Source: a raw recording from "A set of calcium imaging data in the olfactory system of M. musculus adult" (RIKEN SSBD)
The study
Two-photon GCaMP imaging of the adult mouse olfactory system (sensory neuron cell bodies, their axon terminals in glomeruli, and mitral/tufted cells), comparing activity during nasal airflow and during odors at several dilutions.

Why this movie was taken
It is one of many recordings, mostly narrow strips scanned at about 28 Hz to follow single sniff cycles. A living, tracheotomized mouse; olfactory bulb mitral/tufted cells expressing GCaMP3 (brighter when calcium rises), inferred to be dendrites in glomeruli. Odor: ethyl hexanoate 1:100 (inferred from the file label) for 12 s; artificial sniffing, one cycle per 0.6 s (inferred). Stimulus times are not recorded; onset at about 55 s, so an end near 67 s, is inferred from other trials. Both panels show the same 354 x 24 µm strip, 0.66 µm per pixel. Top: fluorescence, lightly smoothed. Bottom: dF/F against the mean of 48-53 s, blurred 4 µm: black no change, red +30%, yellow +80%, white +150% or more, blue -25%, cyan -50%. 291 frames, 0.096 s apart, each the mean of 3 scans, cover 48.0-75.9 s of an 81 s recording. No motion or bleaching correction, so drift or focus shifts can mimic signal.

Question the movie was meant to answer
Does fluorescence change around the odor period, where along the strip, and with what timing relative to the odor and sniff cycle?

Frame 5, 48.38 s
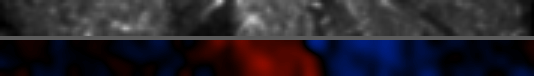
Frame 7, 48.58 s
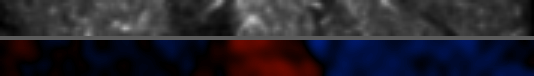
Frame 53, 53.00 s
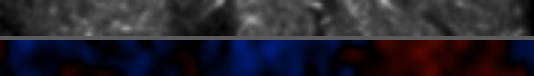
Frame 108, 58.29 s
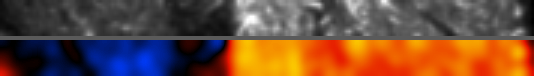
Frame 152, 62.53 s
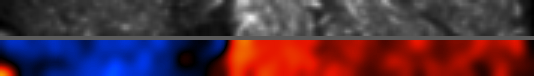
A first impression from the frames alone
The first and fastest-responding glomerulus shuts off after about two seconds while its neighbours remain driven. Seen: the left tufts cross 30% first (55.26 s), reach about 115% at 55.89 s, fall smoothly to below baseline by 57.6 s and lose their sniff ripple, while the central and right-hand tufts keep cycling. Established: strong odor can push sensory neurons into adaptation or depolarization block, and interglomerular inhibition can silence tufts. Inference: short latency with early collapse fits the most sensitive input here being overdriven at 1:100. The loss of sniff ripple also fits missing input, though strong inhibition could hide it.

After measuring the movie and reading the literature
Fastest glomerulus falls silent first under strong odor
In four of four repeats of a strong fruity odor in one field, the glomerulus that responded first gave one large burst and dropped below its resting level within about three seconds while its neighbours kept following each sniff, and it became active again only about five seconds after the odor ended.

Two tests that the proposed cause needs could not be run: lower dilutions in this field and imaging of the same glomerulus's axon terminals. What follows confirms the pattern; the mechanism is inferred.

In 4 of 4 trials the left glomerulus's mitral/tufted tufts respond first, by about 0.1 s over the centre and 0.2 s over the right. They peak near 115% about 0.6 s after onset and are clearly below baseline by about 3 s, while the centre stays near +62% and the right near +29%. All 40 left tile-trials go negative during odor; none of 18 centre/right tiles does in any movie. The trials share field, odor, dose and nearly the same sniff phase at onset, probably in one animal, so this is repeatability and not generality.

Processing is unlikely to have made it. The gray panel, independent of the colour scale, agrees; averaging three scans and a 4 um blur cannot reverse one region for seconds; the dark gap is stable and shifts are small.

One part of the observation needs correcting. The sniff ripple is reduced, from 3.0-3.9% to 1.3-1.8%, not lost. It regrows to 3.4-5.6% with odor still on, then falls to 0.1-0.2% for about 5 s after odor, with recovery from about 72 s and a rise above baseline by 75 s.

The best explanation is overdriven sensory input. In PMC11633753 the first-active, most sensitive glomerulus switches at high concentration to a burst that falls below baseline, with a delayed rebound; sensory terminals show the same switch, and a model attributes it to depolarizing block. PMC8059884 links suppressed mitral/tufted glomeruli to reduced glutamate input.

Several measurements weaken a simple reading. The left falls further when odor ends, which pure block does not obviously predict. After odor 17-18 of 18 neighbour tiles also fall below baseline, so post-odor silence may be a shared process, and inhibition is not excluded. Right-hand ripple declines during odor in 4 of 4, so fading odor could explain the left regrowth. The left leads the centre by 34-42 degrees late in odor, but by 28-54 degrees in recovery too, so I dropped the claim of an odor-specific early phase.

The source, probably Iwata et al. 2017, could not be read, and its label suggests it may plot this field. The finding is real and repeatable but a new case of a known kind. The ripple regrowth is the only part that I did not find in print. A dilution series with an odor-concentration monitor and terminal imaging would decide it.

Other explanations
1. Interglomerular inhibition from driven neighbours, about 12%. For: neighbours are driven throughout odor. Against: left suppression outlasts their excitation by about 5 s and deepens as they stop, 4/4. Weak point: inhibition may outlast its drive, and 17-18 of 18 neighbour tiles undershoot after odor, so a shared process may account for that phase.
2. Feed-forward inhibition within the glomerulus, or intrinsic mitral/tufted block, about 12%. It could silence tufts with input intact. Against: in the published equivalent the terminals collapse too. Not tested here.
3. Fading odor delivery, about 3% as sole cause of the collapse. Against: centre ripple stays at 16-18% to late odor. As a cause of the late left REGROWTH it is a serious rival: right ripple falls in 4/4 (16.2 to 10.0, 13.0 to 10.6, 13.9 to 10.9, 13.6 to 10.8%), though neighbour adaptation would do the same.
4. Artefact or processing, about 3%. Averaging 3 scans (0.096 s, about 6 samples per sniff) blunts ripple equally everywhere and cannot create a seconds-long reversal in one glomerulus. The 4 um blur mixes edges only; interior tiles agree 40/40. The 48.0-75.9 s excerpt hides how the rebound ends. Uncorrected detector offset changes percentages, not sign or timing. The strip is a single plane, so part of the glomerulus is unseen.

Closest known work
NEAREST, opened: PMC11633753 (Sci Adv 2024). Same: first-active glomerulus, rapid full adaptation below baseline at high dose, delayed rebound, in Pcdh21-GCaMP6f mitral/tufted glomeruli; also terminals and a block model; ethyl tiglate and hexyl acetate. Differs: ethyl hexanoate, artificial sniffing and sniff-resolved traces here. Left as possibly new: only the ripple regrowth during odor, which I did not find in the passages read.
PMC8059884 (opened): sustained inhalation-driven glutamate transients become highly adapting at higher concentration; suppression is matched by reduced glutamate input. Differs: iGluSnFR, shorter odor.
PMC4585128 (opened): habituation after 30 s odor is peripheral. Differs: measures later test pulses.
PMC11908152 (opened): sensitive mitral/tufted glomeruli are non-monotonic with dose, modelled by inhibition; authors say it is not rapid adaptation.
PMC5890244 (opened): stereotyped short-latency transient for the strongest ligand, first sniff only.
PMC6666444 (Lecoq 2009, 'Peripheral adaptation codes for high odor concentration in glomeruli'; not available): known only from citations in checks.

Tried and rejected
- Bleaching, focus and drift: rejected by the stable dark gap and small shifts.
- Motion as source of left ripple: after odor left is 0.1-0.2% while the gap keeps 2.1-2.7%, so the measure reads near zero when left activity stops.
- Light spread from the centre: during odor left leads centre and gap.
- Colour-scale saturation hiding early ripple: almost no pixels at the top; gray panel agrees.
- Abrupt stop of drive: left decay tau 0.8-1.1 s, against 0.35-0.38 s for the centre at odor end. Drive may wane over one or two sniffs, but indicator kinetics at high calcium could also slow the decay.
- An early sniff phase specific to odor: dropped. The lead over the centre is also present in recovery (28-54 deg), although the lead over the gap is smaller then (11-34 deg) than late in odor (30-41 deg).
- Duplicate recordings: none.
- Further literature on the regrowth: search limit reached.

